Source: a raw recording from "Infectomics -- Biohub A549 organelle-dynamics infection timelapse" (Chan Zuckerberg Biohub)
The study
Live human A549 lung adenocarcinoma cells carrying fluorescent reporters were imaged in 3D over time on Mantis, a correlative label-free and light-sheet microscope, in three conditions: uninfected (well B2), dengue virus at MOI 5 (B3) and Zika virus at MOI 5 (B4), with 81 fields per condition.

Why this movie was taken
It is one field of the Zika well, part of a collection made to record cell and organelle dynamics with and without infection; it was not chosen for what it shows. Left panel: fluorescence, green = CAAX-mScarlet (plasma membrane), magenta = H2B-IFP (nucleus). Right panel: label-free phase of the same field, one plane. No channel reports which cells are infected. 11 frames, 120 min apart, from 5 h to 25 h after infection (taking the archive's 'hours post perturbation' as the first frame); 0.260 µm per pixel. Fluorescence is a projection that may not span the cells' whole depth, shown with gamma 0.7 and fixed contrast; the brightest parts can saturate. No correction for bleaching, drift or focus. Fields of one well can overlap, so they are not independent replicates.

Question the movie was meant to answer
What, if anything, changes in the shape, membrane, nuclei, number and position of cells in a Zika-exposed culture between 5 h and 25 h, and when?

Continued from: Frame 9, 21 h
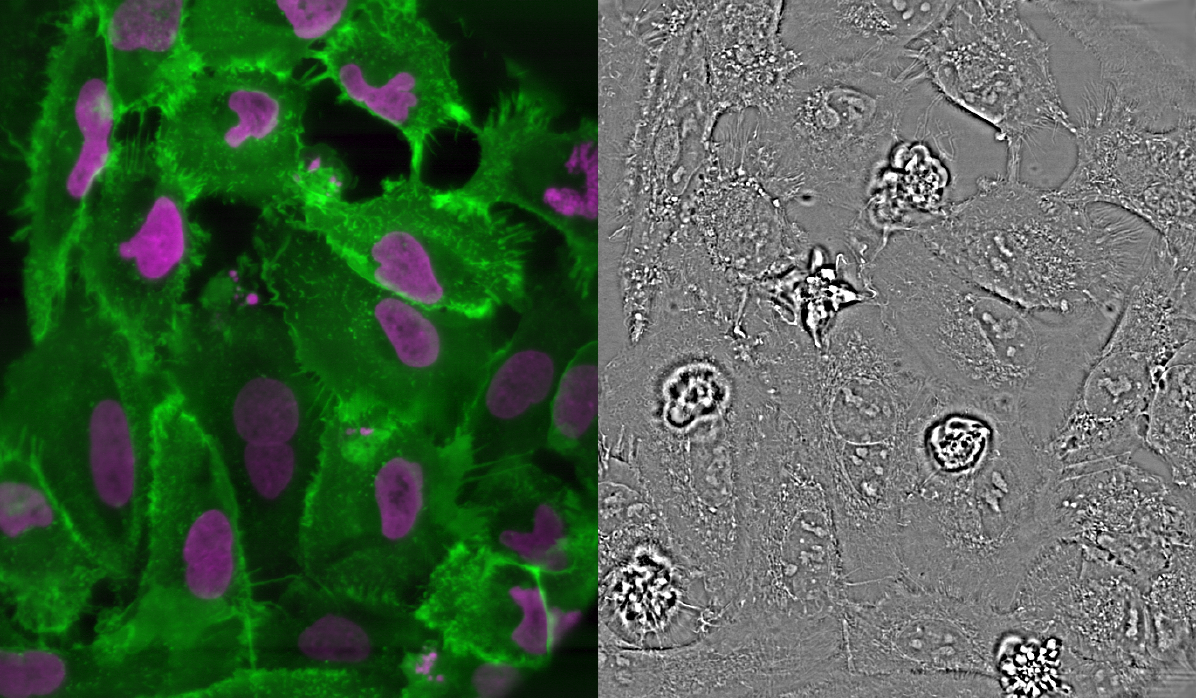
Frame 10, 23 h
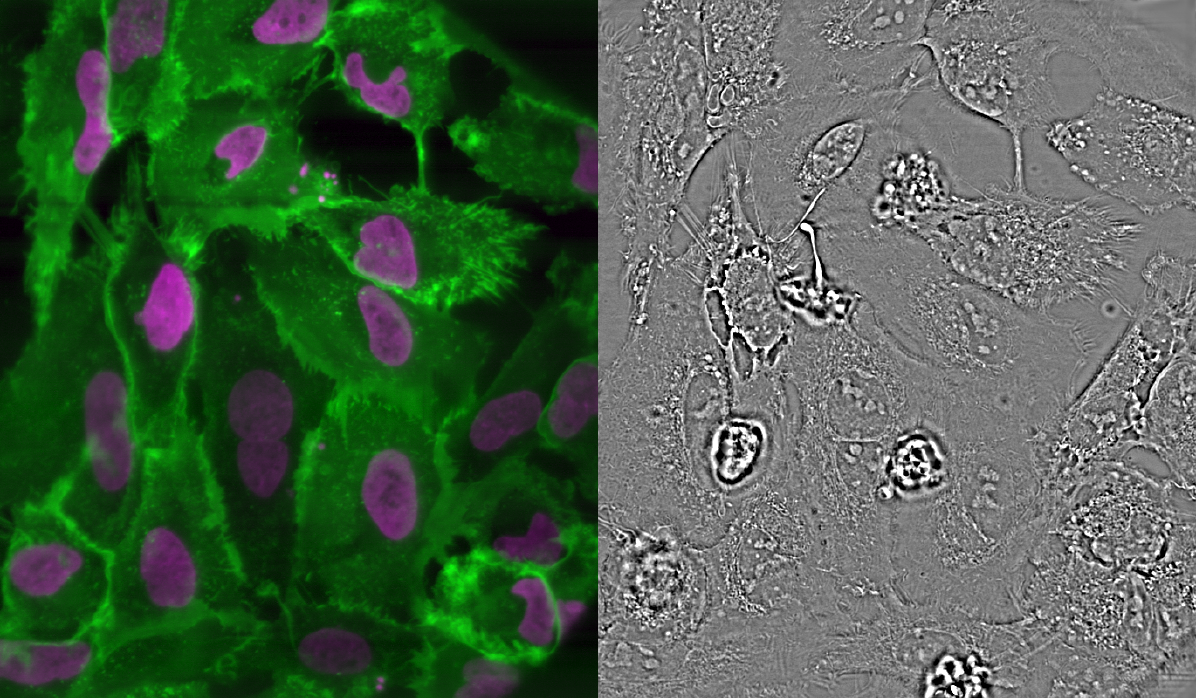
Death pauses here: all the nuclei I can follow from 21 h still have intact, unfragmented chromatin. Their shapes have shifted without collapse, with the U-shaped nucleus at the upper right hollowed more deeply and the budded nucleus's bud smaller. About six deaths in four hours, then no clear new one, suggests individual cells dying at different times rather than a steady loss, though few cells are sampled.

The older remnants keep degrading and moving. H2B is nearly gone from several, and the spiky central body now trails a long tether in phase, as if neighbours were dragging it. A cell with a smooth oval nucleus has moved in at the lower left, where the remnant is less distinct, probably being crawled under or broken down.

Neighbours have nearly covered the central gap, but contacts are failing elsewhere. The budded cell has narrowed, with thick, irregular edges in phase, and a fibre-crossed gap has opened above it. This could be migratory contraction or early detachment before death. The upper-right cell has also drawn back. A cluster of smooth, rounded vacuoles has appeared in the cell beside the two-lobed nucleus, either fluid taken up from outside or swollen internal membrane. None of these changes is specific to Zika.

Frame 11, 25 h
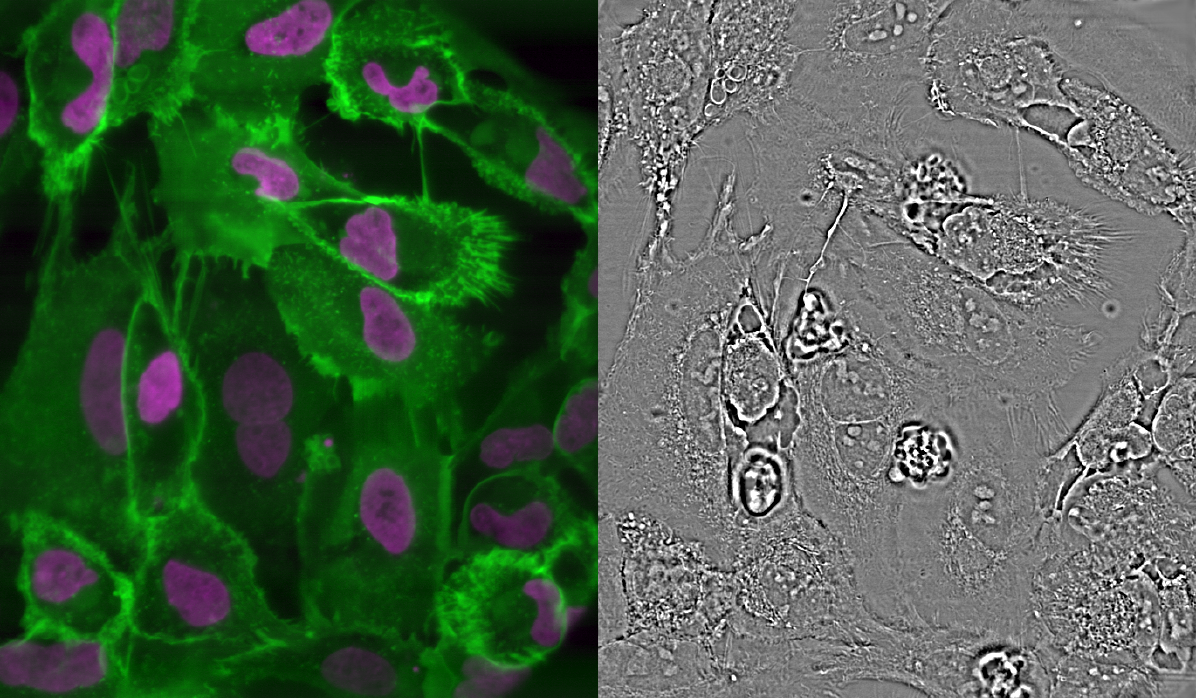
No cell clearly dies in this last interval, so the pause after the 17-21 h cluster now spans two steps. The survivors mainly contract, migrate and lose contacts. The formerly budded cell has pulled down about 20 µm, one nuclear length, trailing long CAAX-mScarlet fibres, probably retraction fibres. Its nucleus is about a quarter smaller, still bright and unfragmented, and the bud is no longer evident. This favours migratory retraction over imminent death, although thick, gapped edges in phase leave detachment possible. A cell at the right margin shows similar thick edges around a smaller nucleus.

The two-lobed cell has withdrawn its long lower edge. One of the presumed 5 h daughters spreads a broad, fringed lamella while its nucleus bends into a kidney shape; the other keeps a deep U, and a lower-right nucleus is also strongly bent. Rounded vacuoles persist in the cell beside the two-lobed one, and CAAX-mScarlet rims some of them, which leans toward macropinosomes over swollen ER. The bent nuclei fit Zika's ER remodelling, but crowding is an alternative. The upper-right cell has come back in and met its neighbour.

Overall, migration and at least one well-supported division preceded a burst of about six deaths. Uninfected fields of the same experiment lack such remnants, so Zika is the likelier cause, but it remains unproven without an infection marker.

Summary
A549 cells keep an epithelial-like sheet closed by crawling, adhering to neighbours and dividing. Between 5 and 15 h, they bridged an open gap by actin-driven spreading and shrank the enclosed hole from about 1,200 to 380 µm²; its smooth, concave edges suggest tension as well. One division low in the sheet, at 11-15 h, is well supported by respreading. An earlier one is likely: two cells with bright chromatin bars at 5 h had enlarged interphase nuclei by 7 h and stayed in the upper sheet as separate cells. The faint pair in the bridge is a different pair of neighbours, which overlapped at 11-15 h and parted again by 17 h.

Several nuclei began bending at about 15 h and were plainly bent by 17 h. Four cells collapsed by 19 h and probably two more by 21 h, with blebbing and fragmented H2B suggesting apoptosis. Survivors spread into vacated space, while other contacts failed. No further clear death followed by 25 h, when survivors were contracting and trailing retraction fibres around shrinking remnants.

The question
This movie answers much of what changed, but not whether Zika caused it. Migration and gap closure dominate at 5-15 h (compare 5, 11 and 15 h). Nuclear bending is conspicuous by 17 h, although lobed nuclei existed at 5 h. Death clusters at 17-21 h, and six remnants are visible at 21 h. By 25 h, survivors have bent nuclei, narrowed bodies, fringed edges and some vacuoles. Cells enter and leave the field, so nuclear counts cannot measure net growth or loss. Three uninfected fields at the same ages show no blebbed remnants at 17-25 h, and mitoses continue there. A separate field of the Zika well also loses cells, from 21 h. This comparison favours Zika, and in other work infected A549 monolayers begin to fail at about 24 h [PMC9431523]. Still, no marker shows which cells are infected, and one well per condition and few cells were compared.

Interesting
1. Death came as a burst, then a pause, in this field. An overlapping view shows one neighbour already dead at 17 h, and the separate Zika field loses cells at 21-25 h, so the burst is not a well-wide moment. Near-synchronous infection, signals from dying neighbours or a shared stress could cause it; chance is possible with six cells. Moderately sure of the timing, unsure of the cause. Test: time deaths across all fields of B2 and B4 with a caspase reporter, then a caspase inhibitor.

2. Several surviving nuclei became kidney-shaped around one-sided hollows. At 17-25 h about 31% of automatically outlined nuclei here were clearly concave, against about 9% in the three uninfected fields; at 9-13 h both were near 5%. Zika's replication membranes cluster on one side of the nucleus in A549 cells by 24 h [PMC13288479] and can bend it into a bean [PMC8699624]; crowding or tumour-cell irregularity could too. Confident in the shape, unsure of the cause, since the same nuclei were counted repeatedly. Test: stain dsRNA, viral NS proteins, ER and microtubules in the same cells and score nuclear curvature.

3. Dead bodies lingered for hours, and one trailed a tether while neighbours moved over vacated space. Neighbours might drag or engulf them slowly. Low confidence: fading H2B could also mean degradation or leaving the projected depth. Test: full-depth imaging with a pH-sensitive label on dying cells.

